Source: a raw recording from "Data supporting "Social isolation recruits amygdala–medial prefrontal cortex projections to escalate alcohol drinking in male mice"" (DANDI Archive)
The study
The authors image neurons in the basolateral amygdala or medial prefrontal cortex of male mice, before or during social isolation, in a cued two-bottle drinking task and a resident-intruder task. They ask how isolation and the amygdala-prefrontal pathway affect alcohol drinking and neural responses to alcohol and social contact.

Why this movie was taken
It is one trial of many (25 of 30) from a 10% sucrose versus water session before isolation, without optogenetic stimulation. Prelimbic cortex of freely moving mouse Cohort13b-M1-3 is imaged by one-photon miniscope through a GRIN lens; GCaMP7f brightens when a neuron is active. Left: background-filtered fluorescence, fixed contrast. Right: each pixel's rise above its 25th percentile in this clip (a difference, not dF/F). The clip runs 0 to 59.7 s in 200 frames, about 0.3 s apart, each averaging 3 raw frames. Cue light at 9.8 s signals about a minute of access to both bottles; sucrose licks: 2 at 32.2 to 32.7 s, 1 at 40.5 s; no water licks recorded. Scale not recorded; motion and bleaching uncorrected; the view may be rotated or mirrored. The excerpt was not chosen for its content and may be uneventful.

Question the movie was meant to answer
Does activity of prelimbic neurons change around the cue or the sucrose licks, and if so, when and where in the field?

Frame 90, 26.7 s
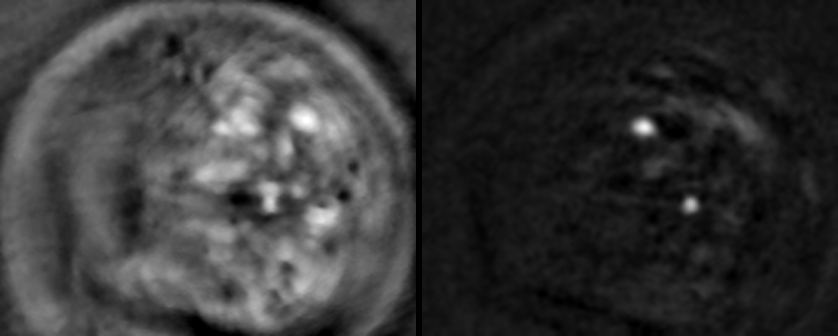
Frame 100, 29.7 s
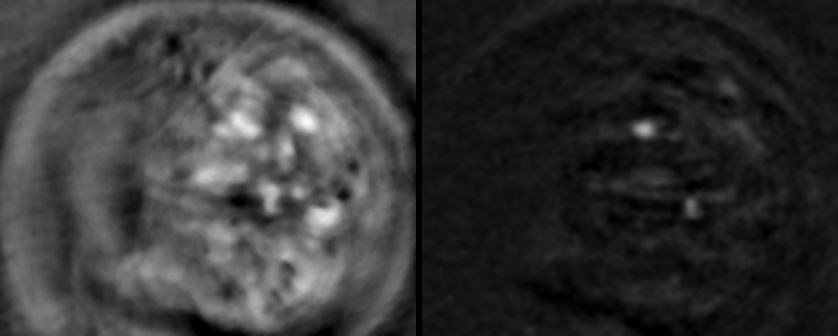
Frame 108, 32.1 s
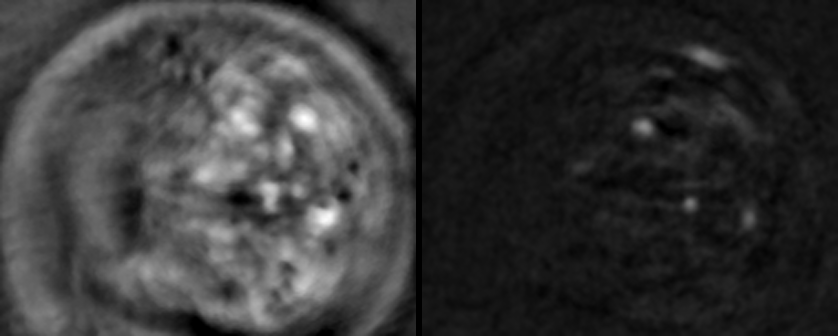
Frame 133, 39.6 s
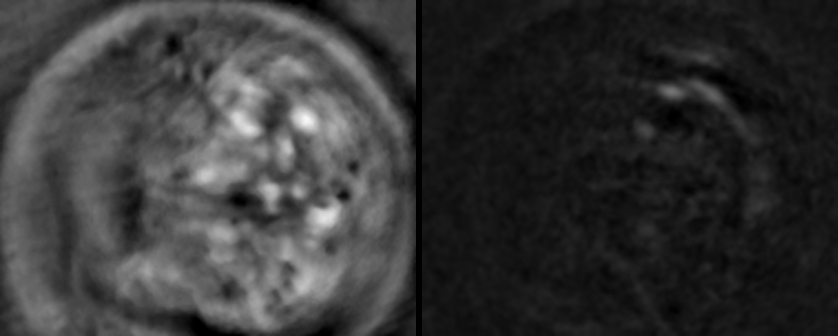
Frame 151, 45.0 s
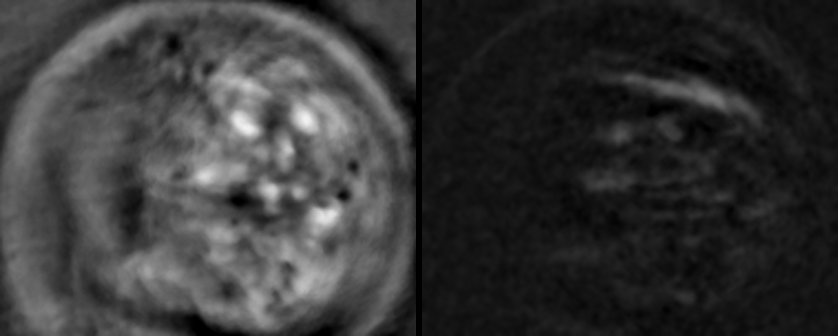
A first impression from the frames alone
A bright cell appears to fall below its own baseline for many seconds, then becomes one of the strongest responders. Seen: from about 25.5 s to 41 s a dark patch sits beside the late joiner in the difference view, close to where the inner source brightens from 45.0-45.6 s. In the filtered view this cell looks less bright at about 27-38 s than at 0-17 s, and is white again by 45.9 s. The darkness is as strong at 35.7 s, when the late joiner is weak, as at 26.7 s, so filter ringing around the late joiner is not a full explanation. The notes treated these dark zones as motion only. Inference: a tonically active cell may have been suppressed across the approach and licking period, perhaps by local inhibition, and then re-engaged; its onset also follows the disappearance of the late joiner's residual signal. Main rival: the arc near the margin begins at nearly the same time (24.9 s), so a focus change or displacement could dim the cell.

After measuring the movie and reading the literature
Apparent silencing is probably a return to rest
A bright spot in a mouse's prefrontal cortex, probably one cell or a few overlapping ones, that seemed to be silenced for many seconds had most likely just finished an earlier bout of activity and gone back to its resting brightness before firing strongly again.

What decides between rest and suppression, a true F0 and many lick-aligned trials, is not available: this is one site in one trial of one mouse, in a band-pass-filtered movie.

The first reader saw a bright prelimbic site turn dark from about 25 to 41 s, then become one of the strongest responders, and proposed sustained suppression. The dimming is real, but its start and meaning were misread. After motion correction the core stands at 92 units in the first 3 s, rises to 100 from 4.5 to 16 s, falls to 90-91 by 20-21 s, stays near 90-91 until 39 s, drifts to 89, and jumps at about 45 s. Twenty-four quiet landmarks did not dim with it, the field mean was flat, and shift regressors leave 8.4-9.7 of the 9.8-unit step.

What changed, most likely, is that the site stopped being active. Its excess at 4.5-8 s and the inverted dark map at 34-37 s match its later transient (r about 0.9), better than at any of 1060 other positions. The match is weaker for 10.5-16 s and 26-31 s (0.70-0.76; 5 and 7 positions as good) and poor for 0-3 s (0.57). The fall resembles a calcium decay of 4.4 s, faster than the neighbours' 7-9 s.

The difference view subtracts each pixel's 25th percentile, so a site active early and late tends to look dark between. Across six movies, 10 of 19 such sites spent most of the 25.5-45 s gap below their percentile, against 6 of 82 other quiet-gap sites. The effect is common, not universal.

Inhibition by the late joiner fits poorly: the core loses 5.6 units before that cell's onset and does not recover while it decays. The late joiner's filter surround darkens part of the site by 5-6% of its peak. The darkness comparison at 26.7 and 35.7 s fails, because both frames are at or near the display floor at different pixels. Levels change little across licks (+1.4 and -1.1 units).

Against this reading, twelve shift regressors alone fit 84% of the core's variance over the compared windows, and non-rigid and axial motion were not tested. My event model took its resting level from the plateau itself, so a loss of tonic firing stays possible.

The nearest paper opened is the source, which counts neurons inhibited around drinking bouts and keeps negative transients; cue-related inhibition in this cortex is established. Nothing is left as new. Percentile subtraction and filtering of the raw data could have produced the 'below baseline' look.

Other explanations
1. Loss of tonic firing during approach and licking (about 8%). The test needed, a true F0 and many lick-aligned trials, cannot be run. For: 39-44 s is the lowest level. Against: the fall is complete about 12 s before the first lick; change across licks +1.4 and -1.1 units.
2. Suppression by the late joiner or local inhibition (about 5%). For: r=-0.86 between core and late joiner at 17.4-27 s; with tau fixed at 7-9 s a small negative coefficient (-0.05 to -0.06) improves the fit. Against: the core had fallen 5.6 units by 16-17 s, before the late joiner's onset (18.3 s); from 27 to 44 s the late joiner falls 1.5 units/s while the core does not recover (-0.15 units/s, r=+0.39); coefficient 0.00 to -0.02 with tau 3-4.4 s. The small negative coefficient is also the size of filter surround (-5 to -6%).
3. Focus or displacement as sole cause (about 5%). Rigid correction and shift regressors leave 8.4-9.7 of 9.8 units, and quiet landmarks do not dim together. Non-rigid registration and axial motion were not tested directly.
4. Filter surround as sole cause (about 1%). It contributes at the lower-right part around 22-28 s; after correction that site is still at 96-97 versus 100.7.
5. Bleaching (about 1%): field mean flat.

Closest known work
PMC13633117 (source, opened; nearest): inhibited mPFC neurons counted per drinking bout; same area and task, but bout-aligned and not a 20 s plateau ending in a strong response.
PMC8277349 (opened): two-photon dmPFC ensembles, one inhibited on reward-cue trials; the kind of suppression claimed, shown over trials and many neurons.
PMC3622888 (opened): rat mPFC units raise or lower firing around lick-bout onset; spikes, not calcium.
PMC11017743 (opened): lidocaine silences spontaneously firing sensory neurons and reveals their true calcium baseline; same principle, different tissue.
PMC8032960 (opened): choice of F0 method changes, and can make negative, reported calcium event amplitudes; same kind of analysis artefact, different preparation.
Left as new: nothing.

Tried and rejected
First automatic scan: found runs under the percentile in every movie but not the inner source; replaced by the early-and-late versus other comparison.
Local un-mixing: the late-joiner template contained the inner cell's early activity in negative, so those traces were not used.
Non-negative deconvolution: fitted baseline ran to the edge of the grid, uninformative; repeated with the level fixed at the 33-44 s median, which assumes that level is rest.
Dark-site search: none at 1.2 units; at 0.3 units the darkest at 25.5-41 s are (130,256) -1.08, (99,315) -0.99 and the strip (292,119) -0.97, so the site is not uniquely dark.
First registration script failed on a library argument.

